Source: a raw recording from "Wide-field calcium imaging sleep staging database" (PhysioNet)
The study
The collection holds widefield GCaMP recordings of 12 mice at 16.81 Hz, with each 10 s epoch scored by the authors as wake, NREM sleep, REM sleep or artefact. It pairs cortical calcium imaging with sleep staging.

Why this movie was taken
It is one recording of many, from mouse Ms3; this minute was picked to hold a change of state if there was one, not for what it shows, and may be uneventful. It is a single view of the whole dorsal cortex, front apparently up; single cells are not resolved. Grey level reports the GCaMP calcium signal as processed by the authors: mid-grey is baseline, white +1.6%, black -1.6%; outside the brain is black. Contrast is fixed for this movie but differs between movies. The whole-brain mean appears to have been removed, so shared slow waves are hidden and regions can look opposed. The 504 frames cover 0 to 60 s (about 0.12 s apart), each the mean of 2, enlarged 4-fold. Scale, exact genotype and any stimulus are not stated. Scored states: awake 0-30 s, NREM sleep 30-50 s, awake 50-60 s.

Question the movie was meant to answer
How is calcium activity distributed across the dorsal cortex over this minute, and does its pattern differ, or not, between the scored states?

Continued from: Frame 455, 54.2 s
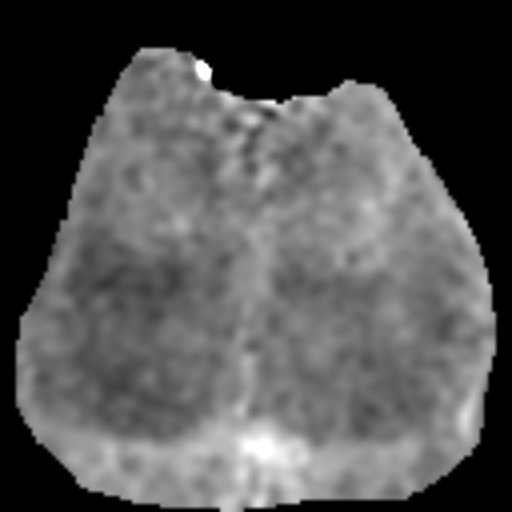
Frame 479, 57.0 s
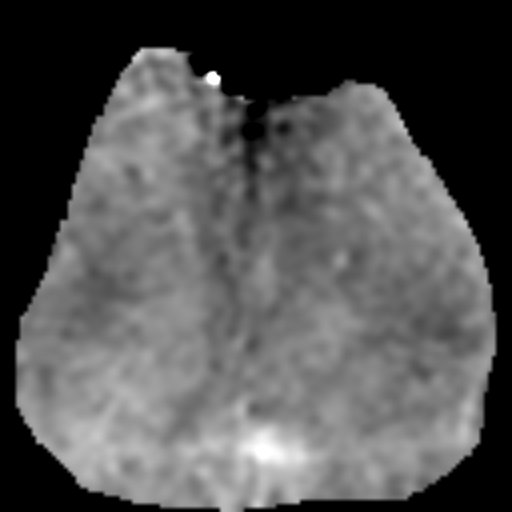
The awake cortex holds its lateral and visual low for about two more seconds and then releases it quickly. Lateral cortex of one hemisphere, probably lateral somatosensory or neighbouring auditory cortex, stays at -0.3 to -0.5% to 56.8 s, with a weaker matching low opposite. Medial parietal cortex fluctuates: it is near the mean at 54.3–55.5 s, low again at 55.6–56.0 and 56.3–56.4 s, with a rise of only about 0.2 s at 56.1 s between. Posterior cortex recovers lastingly only after 56.5 s and is slightly raised by 57.0 s, mainly in one hemisphere, while the lateral patches are still weakening. The rear areas thus recover before the lateral ones. Sensory or thalamic input may return to them at different times, and the pairing fits shared callosal or thalamic drive.

A one-frame darkening of the rear strip at 54.3 s suggests a small brain shift; it does not end the low.

The frontal midline darkens briefly at 55.1 s, then strongly at 56.5–57.0 s, again late in or after a posterior low, as at 41.7 and 49.5 s. Such a repeated delay favours a vascular response over movement. Medial frontal cortex beside it also dips by 57.0 s, so reduced motor activity may contribute.

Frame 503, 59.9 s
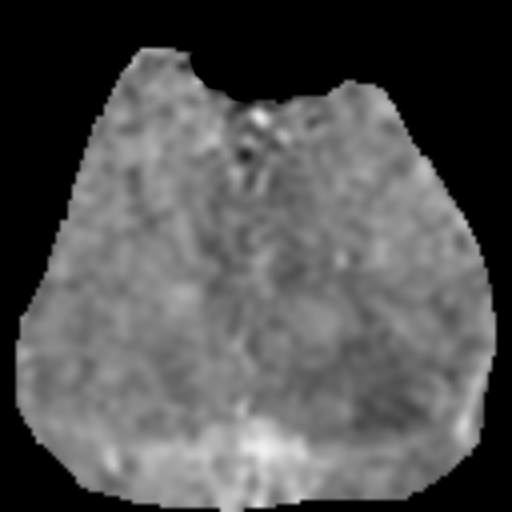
The awake cortex completes one more front-to-back contrast and lets it fade. At 57.5 s posterior cortex is raised on both sides, more strongly in one hemisphere, while a broad bilateral dip covers medial frontal, probably motor, cortex. The frontal midline wedge weakens sharply by 57.8–58.0 s, but the dip persists farther back and weakens only through 58.4–59.2 s. A midline artefact alone therefore cannot explain it; reduced motor firing is plausible, although mean subtraction still leaves the direction uncertain. A brief disturbance along the rear edge at 58.9–59.1 s suggests a small brain shift. By 59.4 s the remaining somatosensory lead is mainly in one hemisphere.

One posterolateral area, probably visual, drops by 58.0 s and stays low, with parietal cortex ahead of it sinking by 59.9 s. That spread fits a single vessel less well; local activity or blood volume could contribute, as the adjacent bright edge warns.

Across this minute, the same slow contrast recurs every 4–8 s in wakefulness and NREM sleep, and faster regional fluctuation is of similar size in both, so no clear state-specific pattern emerges. Shared slow waves, the expected NREM hallmark, would be hidden here.

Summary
The cortex works as coupled areas whose firing depends on thalamic, callosal and arousal inputs. GCaMP here reports only how each area departs from the whole-brain mean. One front-to-back contrast dominates: probable motor cortex falls while somatosensory and parietal cortex rises. It peaks in scored wakefulness (0–30 s) at about 8.0, 12.3, 17.4 and 23.5 s, in NREM sleep (30–50 s) at 36.9 and 42.4 s, and then at 50.2 and 57.9 s. The opposite balance appears between them, most clearly at 19, 27, 40 and 47.5 s. The largest contrast, at 23.5 s, includes a posterior jump that begins about 0.3 s before signs of brain movement. The second largest peaks almost exactly at the scored awakening. In early NREM, paired lateral somatosensory patches stay raised for about two seconds from 31.7 s, then rapid regional reversals run to about 35.9 s. Lateral and visual areas are low from about 52.5 to 56.8 s. Each main contrast is followed, roughly a second later, by brightening at the frontal midline, which is probably vascular. The rear midline stays mostly bright in both states, probably partly from blood volume or non-cortical tissue.

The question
The movie answers this partly. Relative calcium activity is organised mainly along a front-to-back axis, often unequally in the two hemispheres. That organisation does not clearly differ between states: the contrast recurs every 4–8 s, with successive peaks 4–6 s apart in early wakefulness, 5.5 s in NREM and just under 8 s around the awakening. This is far slower than delta waves. Rapid regional fluctuation (about 1–4 Hz) is no larger in NREM overall, and the reversals at 34–35 s have waking equals at 22 and 56 s. The 30 s boundary brings no abrupt switch. The 50 s boundary coincides with a strong contrast that would suit an arousal, but the same pattern occurs within both states. Clear edge disturbances, probably brain movement, occur seven times in 40 s of wakefulness and not in 20 s of NREM, as expected of sleep, though one minute is a small sample. Mean subtraction hides shared slow waves, so this does not show that the states are alike overall.

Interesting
1. The front-to-back contrast survives across states. It could be an intrinsic network mode that sleep modulates but does not create. I am confident that it recurs, less so that it is purely neuronal. Test: restore the global signal, correct for haemodynamics, and compare its strength and timing across many epochs and mice.

2. The frontal midline follows the contrast by about 1.2 s (correlation 0.8), in wakefulness and in NREM, and does so at the same delay in two further recordings of this mouse. Blood oxygenation follows cortical GCaMP by 0.6–1.5 s in other mice (PMC5648115), so this is probably a vascular signal in the sagittal sinus that remains after processing. Confidence is high in the delay, moderate in the cause. Test: compare the raw reflectance channels, or image a calcium-insensitive fluorophore.

3. Paired lateral somatosensory patches rise at 31.7–34.5 s, soon after scored NREM onset. They could be locally uneven sleep activity, or responses to whisker or face twitches. Somatosensory cortex was more active in NREM in other mice (PMC9653484). I am fairly sure of the pairing, but unsure of the cause or of any link to sleep, since it happened once. Test: align many sleep onsets with EEG, EMG and whisker video.

